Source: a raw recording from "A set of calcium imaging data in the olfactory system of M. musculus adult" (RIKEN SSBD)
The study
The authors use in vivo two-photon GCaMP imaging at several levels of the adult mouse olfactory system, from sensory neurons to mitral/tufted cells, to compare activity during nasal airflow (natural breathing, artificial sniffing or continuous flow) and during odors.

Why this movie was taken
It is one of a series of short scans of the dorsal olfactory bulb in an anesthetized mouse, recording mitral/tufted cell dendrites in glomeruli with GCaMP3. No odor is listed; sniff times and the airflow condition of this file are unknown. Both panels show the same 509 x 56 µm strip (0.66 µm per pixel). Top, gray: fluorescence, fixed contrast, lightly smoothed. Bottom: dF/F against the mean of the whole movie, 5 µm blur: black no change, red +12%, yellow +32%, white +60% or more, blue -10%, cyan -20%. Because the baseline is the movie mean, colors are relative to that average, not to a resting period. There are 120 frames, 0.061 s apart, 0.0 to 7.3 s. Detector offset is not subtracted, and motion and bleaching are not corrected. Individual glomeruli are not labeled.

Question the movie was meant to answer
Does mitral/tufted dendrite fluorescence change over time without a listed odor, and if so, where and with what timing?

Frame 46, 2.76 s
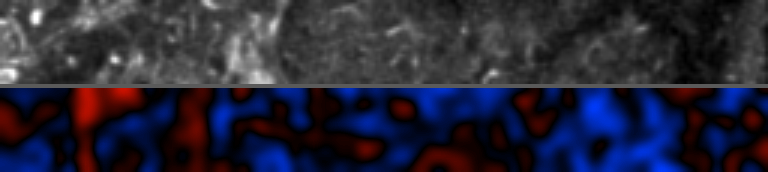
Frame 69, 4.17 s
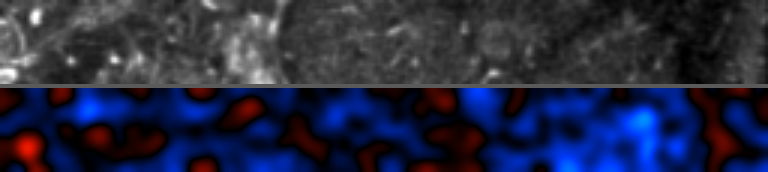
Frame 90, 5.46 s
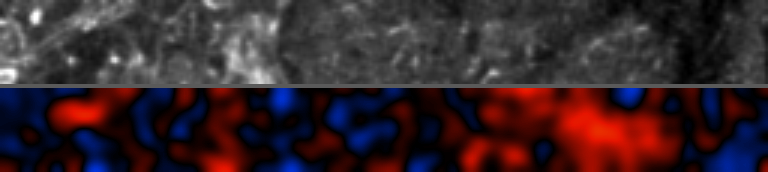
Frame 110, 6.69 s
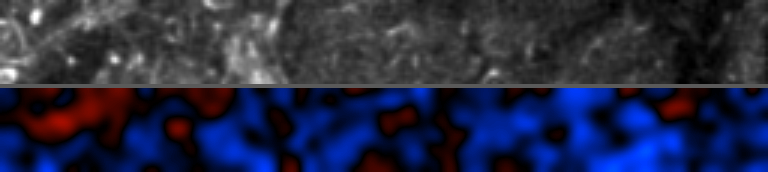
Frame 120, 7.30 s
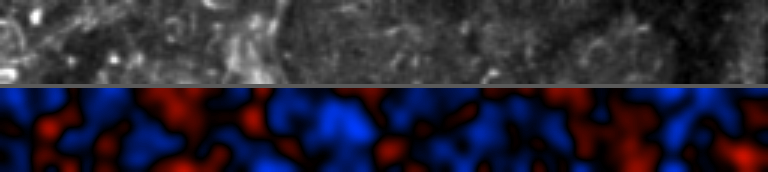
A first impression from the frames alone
A dendrite-like bundle gives a two-peaked transient on the breath interval after a long low period. Seen: the bundle is low for most of about 3.0-3.9 s and again at 4.2 s. It then stays raised from about 5.0 to 5.85 s, with peaks near 5.1-5.2 s and 5.6 s and a partial dip near 5.4 s, and returns to average by 6.0 s. The signal follows the bundle's long axis, and no opposite-signed flank shows. Known: GCaMP3 partly sums inputs about 0.4 s apart. Inference: a few principal-cell or interneuron processes were recruited on two successive breaths and skipped the others. This would be sparse, breath-gated activity on top of the continuous glomerular rhythm. The preceding low could be inhibition, lower tonic firing or a change in focus.

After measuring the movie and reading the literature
A dendrite bundle brightens twice, off the beat
In an anesthetized mouse given no listed odor, one small bundle of olfactory bulb nerve processes brightened twice about half a second apart, an interval longer than the regular 0.36-second, breath-like rhythm of a nearby group of processes, although loosely timed responses to two breaths cannot be ruled out.

Four tests that would settle this cannot be run: there is no respiration trace, z-stack, calcium-insensitive label or second recording of the bundle. The cause and the cell type are untested.

What is seen is one event in one bundle. Fluorescence averages -12% at 3.0-3.9 s, rises to +27%, dips to +14%, returns to +22%, and is near average by 6.0 s. Both halves show it, and the same ROI elsewhere never rose more than 6% over a comparable window, against 21% here. In-plane shifts are negligible, nearby puncta are steady, and the high and low maps are mirror images. An axial shift confined to this structure is unlikely but not excluded; one spot about 48 µm away is brighter during the low.

The timing claim needs narrowing. The peaks are 0.47 s apart (0.42-0.51), while the glomerular cycle, presumed to be breathing, has a median of 0.36 s. Two of nine bundle peaks fall near a glomerular peak, no more than chance. Strictly timed pulses fit worse, and injected pairs without jitter never gave this interval in 442 two-peaked runs. With 0.06-0.10 s of jitter per pulse, however, 16-58% did. So strict "on the breath interval" timing is not supported, but loose gating survives. Nor does the bundle demonstrably ignore the rhythm: its breath component is 1.8% (p=0.067), against 2.6% in the neighbouring tuft.

The low is not special: comparable depths occur near 0.6 and 2.5 s, and the movie-mean baseline is raised by the later peaks. Inhibition is not shown.

Could processing have produced it? The top panel is 8-bit, gamma-adjusted, lightly smoothed and from a compressed file, and the record says most strips ran near 28 Hz while this one is at 16 Hz, so frame averaging is possible. None of these would create a change confined to one bundle, but averaging could blur the peak times. A 7.3 s excerpt and a strip edge that cuts the bundle limit any statement about rarity or extent.

Other movies show different fields. Slow patches occur in two of three at the preset threshold and three of three at lower ones, none in shuffled frames; none shows the two-peaked event.

My reading is spontaneous activity in one or a few processes, not strictly timed to breathing (about 65%). The nearest opened paper finds 67.5% of tufted and 17.8% of mitral cells sniff-locked (PMC7378796), so unlocked activity is ordinary; only the compartment-level example remains. PMC3578271, which saw no spontaneous neuropil transients except with deep breaths, is a contrast. The source paper could not be read.

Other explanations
1) Two successive breaths recruit the bundle (first reader): about 22%. For: glomerular peaks at 5.11 and 5.46 s lie near the event; latency jitter of 0.06-0.10 s can reproduce the interval; a weak breath component is possible. Against: strict timing gives the interval in 0 of 442 two-peaked runs and fits worse; peak phases 0.06 and 0.46; breath band holds 2.4% of bundle power against 78% in the glomerulus.
2) Axial focus change or tilt: about 8%. For: no z-stack or inert label; one spot is oppositely signed during the low. Against: puncta and nearby tuft steady, no opposite flank, mirror-image maps, the 2.7 s excursion limited to part of the bundle.
3) Blood flow or bleaching: about 3%. Against: confined, reversible, sub-second.
4) Noise, averaging or display: under 2%. Against: independent halves agree and nothing equal occurs elsewhere.
The low (3.0-3.9 s): lower tonic activity, or simply the quiet state below a mean raised by later peaks. Inhibition is not shown.

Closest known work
Nearest opened: PMC7378796 (passages): GCaMP6f in anesthetized mice; 863 of 1,278 tufted (67.5%) and 315 of 1,770 mitral cells (17.8%) significantly sniff-locked, so many are not. Same: principal-cell calcium without detected breath locking. Differs: somata and inhalation-triggered averages. Left as new: only one example of a two-peaked event confined to one bundle of processes.
PMC3166066 (opened, passages): rat bulb units; 67% of units with respiration recorded were synchronised, spontaneous activity survives lidocaine on the nerve, cites external tufted bursting. Same: activity not driven by nasal input. Differs: units, no imaging.
PMC6597857 (opened, passages): clean-air responses in 22 of 231 superficial tufted and 0 of 89 mitral cells; baseline activity could fluctuate over a trial. Differs: artificial inhalation at 0.25 Hz, somata.
PMC3578271 (opened, passages): dye-loaded glomerular neuropil showed no spontaneous transients except with deep breaths, and 12 of 13 cells fired non-uniformly over respiration. This speaks against breath-independent events being common there; dye and cells differ.
PMC3610170 (opened, passages): GCaMP2 mitral/tufted odor responses, sniff-locked under anesthesia.
PMC5179112 (abstract only): respiration-synchronised bursts without odor.

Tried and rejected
Circular-shift null for breath locking: rejected because shifting a regular rhythm only changes phase; replaced by phase randomisation. The claim that the bundle ignores the breath rhythm: withdrawn, because its 1.8% component is close to the 2.6% of the neighbouring tuft. Exclusion of all breath gating: withdrawn after the injection test. Treating the distant spot as an opposite-signed flank: rejected, r=-0.15 and a different time course. Using the other movies as repeats of the same field: rejected. Patch counts by peak amplitude: replaced by a spectral ratio with shuffled frames, then checked at four thresholds. Z-score against the bundle's own trace: uninformative, since that trace itself fluctuates.

